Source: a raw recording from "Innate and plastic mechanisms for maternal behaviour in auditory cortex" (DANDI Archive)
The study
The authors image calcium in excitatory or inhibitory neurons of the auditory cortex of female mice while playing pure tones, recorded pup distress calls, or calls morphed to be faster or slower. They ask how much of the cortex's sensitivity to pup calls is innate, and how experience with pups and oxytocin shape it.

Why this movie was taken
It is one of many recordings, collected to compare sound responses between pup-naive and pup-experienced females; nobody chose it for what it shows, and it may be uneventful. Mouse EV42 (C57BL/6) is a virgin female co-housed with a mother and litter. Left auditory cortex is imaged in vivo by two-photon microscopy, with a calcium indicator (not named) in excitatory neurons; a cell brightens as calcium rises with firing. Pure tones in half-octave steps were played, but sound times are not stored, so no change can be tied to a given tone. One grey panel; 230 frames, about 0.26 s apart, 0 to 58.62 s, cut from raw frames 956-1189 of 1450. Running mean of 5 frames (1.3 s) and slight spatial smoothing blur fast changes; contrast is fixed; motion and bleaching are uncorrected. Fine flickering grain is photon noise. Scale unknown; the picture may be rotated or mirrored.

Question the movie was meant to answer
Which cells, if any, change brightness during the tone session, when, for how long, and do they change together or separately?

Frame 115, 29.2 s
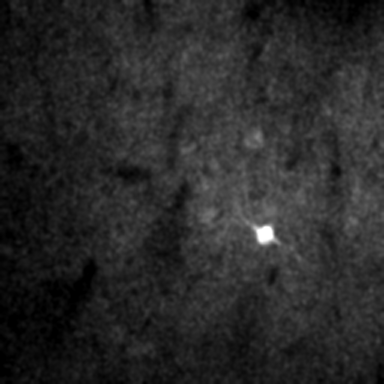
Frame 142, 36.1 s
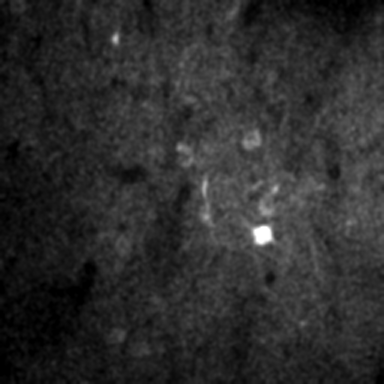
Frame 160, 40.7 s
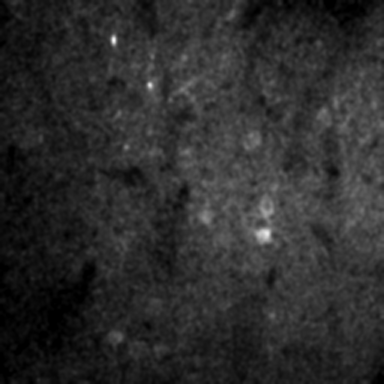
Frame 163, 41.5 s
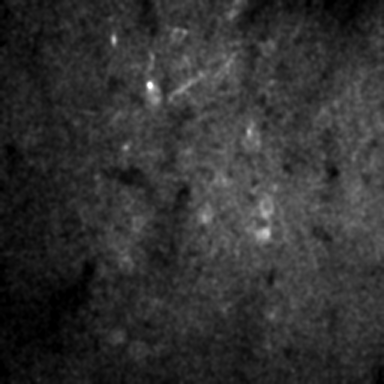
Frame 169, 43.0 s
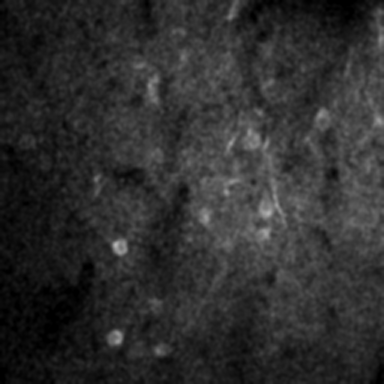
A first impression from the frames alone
One excitatory neuron holds near-saturating calcium for about ten seconds with no visible partner. Seen: the soma goes from a faint patch at 28.4 s to display saturation by 29.2 s, keeps a saturated core until about 40 s, and lights processes at opposite poles. The neuropil and the steady central cells do not rise with it at onset. Established: a brief burst reported by common indicators usually decays within a second or a few. Inference: repeated bursts, persistent firing, a dendritic plateau, or abnormal calcium handling in an overfilled or unhealthy cell could sustain it. A single tone is an unlikely sole cause, although a series of tones could re-drive the cell. The summary reports that this site stayed dim in a pup-call recording of apparently the same field, perhaps at another depth.

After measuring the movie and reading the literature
One neuron's long glow is several bursts merged
A mouse auditory-cortex neuron that seemed to stay lit for about ten seconds actually brightened in at least two, and probably three, steps. Fixed display contrast and slow signal decay made it look like one glow, and episodes of 8 s or more occur in at least one cell of all six movies examined.

What cannot be tested comes first. Spikes were not recorded and sound times are not stored, so neither the mechanism nor any link to tones can be established.

What is seen is one event in one cell. Between 28.4 and about 40 s it becomes the brightest object in the field, with a process lit at each pole. Its onset is nearly solitary: 2 of 150 active sites rise in that second, against 17 and 27 at other moments by the same test.

The word 'holds' does not survive. The display clips at 2030 raw units and each frame averages 1.3 s. A rim re-centred on the cell in every frame has peaks near 29.7, 34.3 and 37.5 s in all four quadrants, and area above two of three thresholds agrees. The dip near 32.3 s is firm, since even the clipped core shrinks to 40%. The dip near 35.6 s is shallower, is missed by the highest threshold, and comes just before a small leftward shift and a change in a nearby dark gap, so part of the third rise may be movement. Clipping and averaging thus produced the apparent plateau, though not the event itself.

Repeated bouts fading at about 1.8 s fit this shape. One ordinary transient could not stay clipped so long, and the final fade lies within the range of other cells in this movie. Against a pure train, the signal never returns to baseline and the first trough fades more slowly, at about 3 s, so weak firing between bouts remains possible. The first reader listed repeated bursts, but beside plateau and sick-cell readings that find less support.

It is also not rare here. Episodes of 8 s or more occur at 10 of 132 bright sites, at least one in each of six movies, two of them from naive animals, and all 10 are multi-humped. Among the 52 episodes of 4 s or more, half are single-humped, so this does not extend to every long event. The same cell's matched site stays dim in the mouse's pup-call movie, while another cell there shows a three-humped 14 s episode.

The record does not mention such events, and the paper could not be opened. The nearest opened study describes sparse bursting cells in trained mice, with bursts of 100-200 ms; sparse strong firing in auditory cortex is well described. My judgement is an ordinary multi-bout episode that looks like a plateau because of clipping and averaging.

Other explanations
1. Weak persistent firing between bouts (about 25%; can coexist with the best account). For: no return to baseline, 3 s trough decay. Against: modelled drive drops strongly between bouts.
2. Dendritic or intrinsic calcium plateau (about 5%). For: processes are lit. Against: the soma falls and re-rises. Membrane potential was not recorded.
3. Overfilled or slow-clearing cell (about 4%). For: very bright, decay above the median. Against: dim at rest, dimmer centre at frames 113-114, decay in range. Its full 1450-frame history was not available.
4. Motion or focus as the cause of the whole event (about 2%). For: frame correlation drifts from 0.98 to about 0.92. Against: centroid steady at onset, no step in other structures at 28.7 s. A small shift could contribute to the third hump. A patch-wise motion test failed to run.
5. Tone re-driving (cannot tell). Sound times are not stored; a search for a common onset period found none (best 3.85 s, p = 1.0), but it is weak and does not exclude pseudo-random tones.

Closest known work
- Nearest opened: PMC7459331 (keyword passages). Two-photon imaging plus loose-patch in A1 layer 2/3 of trained mice; sparse cells give high-rate 'prolonged' bursts with large calcium signals. Same: sparse, strong, cell-specific events. Differs: bursts last 100-200 ms, locked to a trained sound, electrically verified. Left as new here: only that one cell's episode spans about 11 s in several humps, which is not remarkable in this dataset.
- PMC10703882 (not opened): follow-up on holistic bursting cells.
- PMC2214813 (opened at passages): awake rat A1 cell-attached; sparse lognormal firing, transient and sustained tone responses. Differs: spikes, rat, sub-second.
- PMC8060029 (opened at passages): GCaMP6 against spikes; decay is longer for 6s than 6f, bursts over 5 spikes excluded.
- PMC8387235 (opened at passages): related maternal-behaviour study with fibre photometry; no single-cell events in the passages read.

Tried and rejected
- Mis-centred registration and traces: discarded.
- Common-period test for tone pacing: negative and weak.
- Absolute height above clip: artificial-clipping control errs by up to about 60%, so heights are not used.
- Fixed left-sided rim: open to a small shift, so repeated with a re-centred four-quadrant rim and with area; humps remain, the last split weaker.
- Patch-wise motion: failed on a software error, no result.
- Source paper: unavailable.

